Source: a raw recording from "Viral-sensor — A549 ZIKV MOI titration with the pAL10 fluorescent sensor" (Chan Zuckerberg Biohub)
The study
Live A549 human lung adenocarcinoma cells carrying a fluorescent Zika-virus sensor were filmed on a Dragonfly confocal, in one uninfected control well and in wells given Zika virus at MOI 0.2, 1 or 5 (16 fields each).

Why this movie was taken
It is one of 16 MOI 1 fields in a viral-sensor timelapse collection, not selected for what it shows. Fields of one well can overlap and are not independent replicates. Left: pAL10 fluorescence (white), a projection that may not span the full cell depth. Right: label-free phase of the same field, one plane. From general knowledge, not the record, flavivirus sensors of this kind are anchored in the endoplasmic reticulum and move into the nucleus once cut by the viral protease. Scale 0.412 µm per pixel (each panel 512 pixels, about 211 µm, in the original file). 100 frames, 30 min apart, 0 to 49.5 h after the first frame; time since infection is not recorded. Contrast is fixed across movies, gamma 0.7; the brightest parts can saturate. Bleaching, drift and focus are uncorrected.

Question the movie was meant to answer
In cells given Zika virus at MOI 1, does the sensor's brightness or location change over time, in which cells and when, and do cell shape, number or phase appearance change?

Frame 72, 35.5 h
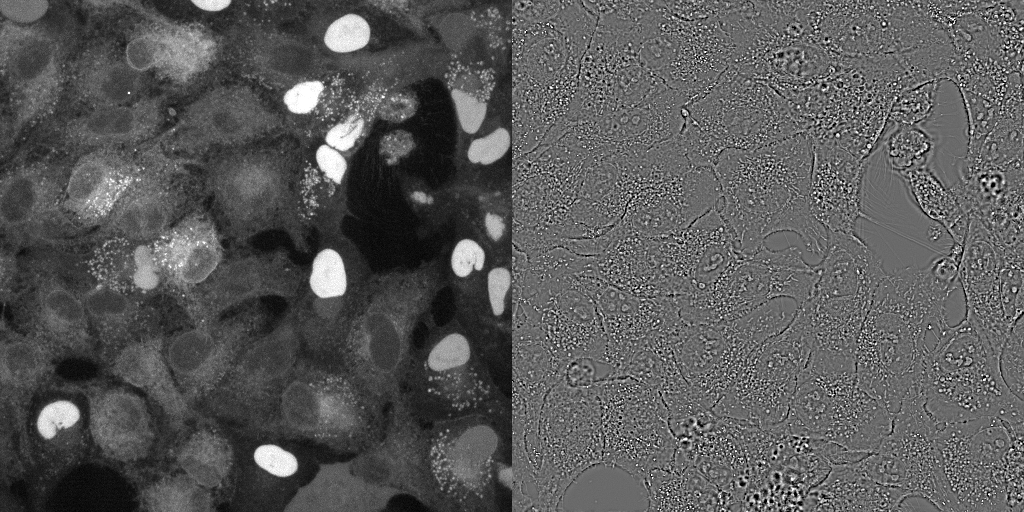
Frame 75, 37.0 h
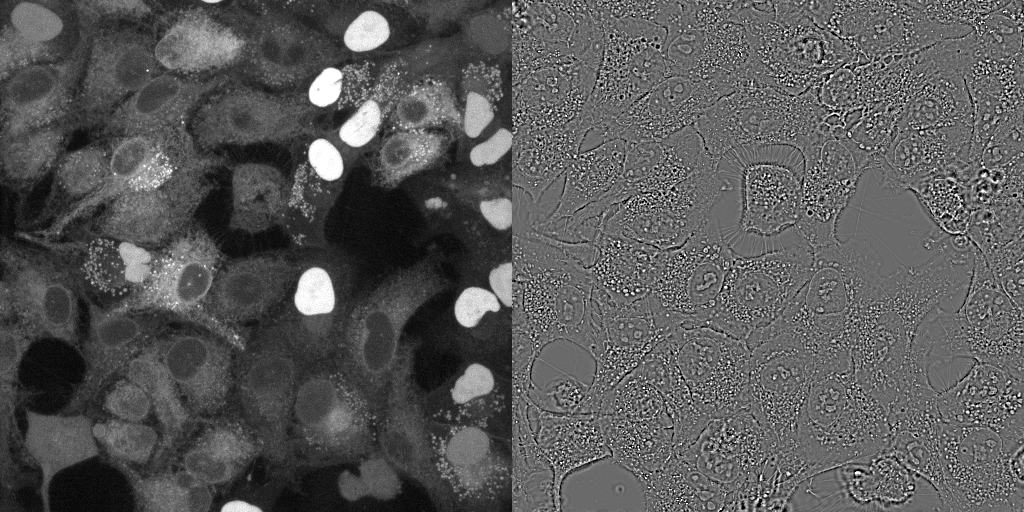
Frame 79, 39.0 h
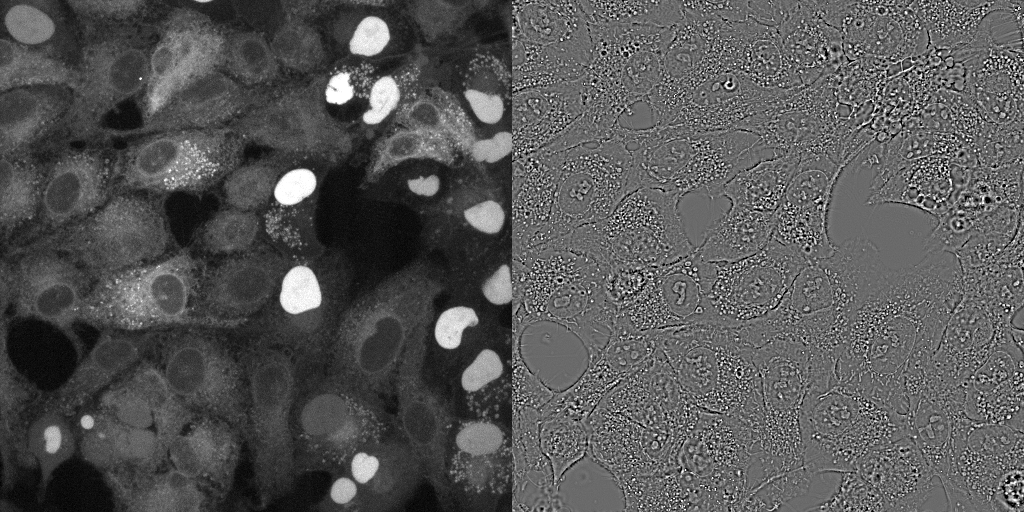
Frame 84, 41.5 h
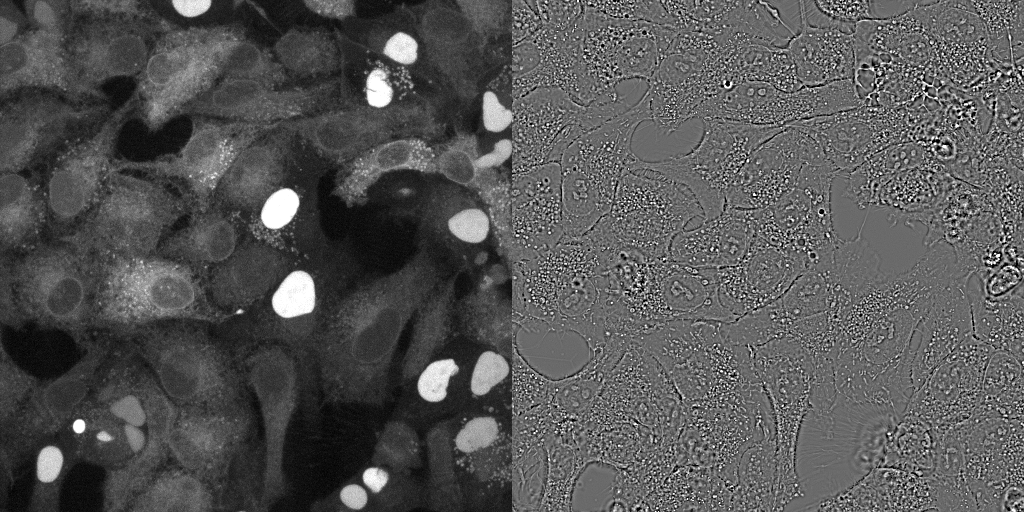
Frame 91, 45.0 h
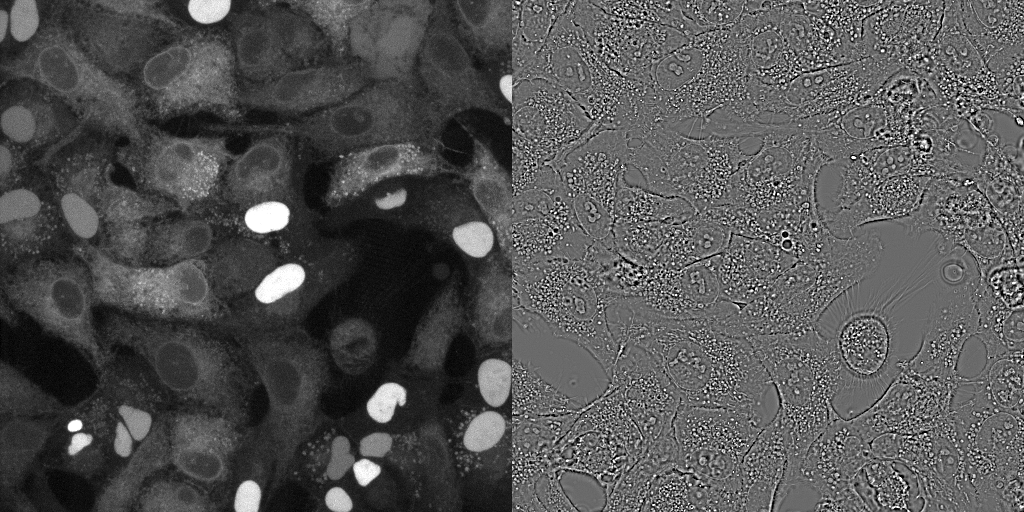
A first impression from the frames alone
Divisions of protease-positive cells seem to leave small, unequal or lobed daughter nuclei. Seen: the bottom-edge pair is compact and unequal. The lower-left division leaves one oval nucleus beside a tiny saturated body that persists to the end, and the last central division leaves one compact and one lobed nucleus. Protease-negative cells in the same field mostly return smooth oval, rimmed nuclei. Inference: infected mitosis may missegregate chromosomes or reseal the envelope poorly, giving micronucleus-like bodies. Few events, and the last pair is observed only just after division.

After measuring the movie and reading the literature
Misshapen nuclei after division, but uninfected cells too
In one well given Zika virus, 6 of 8 followed divisions of sensor-positive cells ended with some lobed, notched, unequal or broken nucleus, but only 1 pair was strongly unequal, an uninfected cell also made a two-part nucleus, and without a DNA label or matched counts an effect of the virus on division is untested.

First, what is missing. There is no DNA label, and my attempt to measure age-matched daughters in uninfected cells mostly failed. Whether infection causes these shapes is therefore untested.

When a responding cell enters mitosis, its reporter floods the cell and is taken up again as nuclei re-form, so divisions are easy to time. I followed 8 such divisions, chosen by eye, in four fields of one well. Six ended with some irregularity (lobe, notch, bud, inequality or break-up); one pair was strongly unequal.

That pair is the lower-left one. Phase shows two rounded daughters at frame 78; at 83 their nuclei measure about 136 and 33 µm². The tiny saturated sphere the reader highlighted is a third object. It is already sharp at frame 75, when the mother has just filled, and its total signal rises from 3.6 to at least 31.8 by frame 83. It predates that anaphase. An importing compartment is favoured, but its owner is unclear and movement into the projected depth was not excluded.

The bottom pair is compact but not lastingly unequal, 98/71 then 70/74 µm². The central pair is small, 50 and 63 µm², with one lobed nucleus seen for about an hour. The few negative daughters I could trace in this field were smooth, 103-140 µm².

Elsewhere in the well, one other4 daughter was lobed with a bud. A cell in other3 stayed mitotic about four hours, re-formed one visible misshapen nucleus and broke apart. The other5 pair became smooth and equal. The other4 lower-left pair looked ordinary but is cut by the image edge.

Three points weaken a virus-specific reading. An uninfected daughter showed two rimmed nuclear parts at frame 68, single by 71. A responding nucleus in other3 became bilobed at frames 60-63 without releasing reporter, and three of the eight mothers were notched before mitosis. And filled nuclei display small lobes brightly, while negative nuclei hide them. Against my own reading stand the 6 of 8 count, the 4:1 pair and the fatal division.

The shapes are partly confirmed; the cause cannot be decided. The record is silent. The core idea is published: Zika-infected neural progenitors show lagging chromosomes, micronuclei and death of progeny. What would be new is the same in A549 cells sorted by protease activity, which I put at 18%.

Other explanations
1. Infection-linked mitotic error (missegregation or multi-part nuclear re-formation), about 30%. For: 6 of 8 irregular, the 4:1 pair, the other4 bud, the other3 division of about 4 h then death; published in Zika-infected neural progenitors. Against: no DNA label, no control rate, at least one smooth equal pair, an uninfected counterexample, a cancer line.
2. Nuclear lobulation in protease-active cells without division, about 15% as the main cause, and compatible with either of the others. For: other3 frames 60-63 (1 cell), notched mothers. Against: it does not make unequal pairs; two overlapping nuclei in projection could mimic the other3 case.
3. For the ball only: a micronucleus of either cell, a piece of the mother nucleus that stayed enclosed, or a shed cell fragment. The over 8-fold rise favours an importing compartment (about 65%), but movement into the projected depth could also raise it and was not tested.
4. Projection, saturation, overlap or edge cropping as the main source: under 10%. Saturation inflates bright areas; overlap confuses ownership at lower left; the edge cuts the bottom pair late and one other4 daughter. These cannot easily make the lower-left inequality, which lasts from frame 79 to 100.
5. Early death of daughters: fits other3 only.

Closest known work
Nearest, PMC5180086 (passages opened): live imaging of Zika-infected human neural progenitors with H2B-mCherry; lagging chromosomes, micronuclei, multipolar division, death of progeny, more abnormal mitoses than mock (Fig. 6A-E by caption). Same: infected divisions with small bodies and loss of progeny. Differs: neural cells, DNA label, mock counts. What is left as new is only the cell line (A549) and scoring by protease sensor, and neither is shown here with a control rate.
PMC5303270 (passages opened): extra centriolar foci in HeLa, RPE-1 and CHME-5; multipolar spindles in HeLa and CHME-5 but not RPE-1; spindle positioning defects; similar phenotypes with dengue in HeLa. Immunofluorescence; I found no live daughter nuclei in the passages read.
PMC4837584 (abstract only): hypothesis that Zika impairs the mitotic apparatus.
PMC7354628 (abstract only): dengue/Zika protease cleaves nuclear pore proteins.
PMC9640912 (abstract only): protease-cleaved live ER reporter in dengue infection.
PMC10308086 (abstract only): rounded nuclear forms just after mitosis; supports age matching.

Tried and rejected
Rim tracing of ER-excluded daughter nuclei failed on most uninfected nuclei; failed traces were discarded, so there is no negative-versus-positive statistic. Population solidity of bright nuclei was contaminated by bright ER, visibly in uninfected other8, and was not used. The same contamination affects other3 before frame 64 and the dim pairs in a check. Mitotic duration was not measured in negative cells, so the 1.5-2 h seen in the three named divisions and about 4 h in other3 have no control. Other movies were scanned by alternate frames and crops, so counts are not a census. Treating the tiny saturated body as a daughter nucleus was rejected because it precedes nuclear re-formation. A tiny bright nucleus in other5 (frames 58-67) has no visible parent division. First script failed for a missing module.

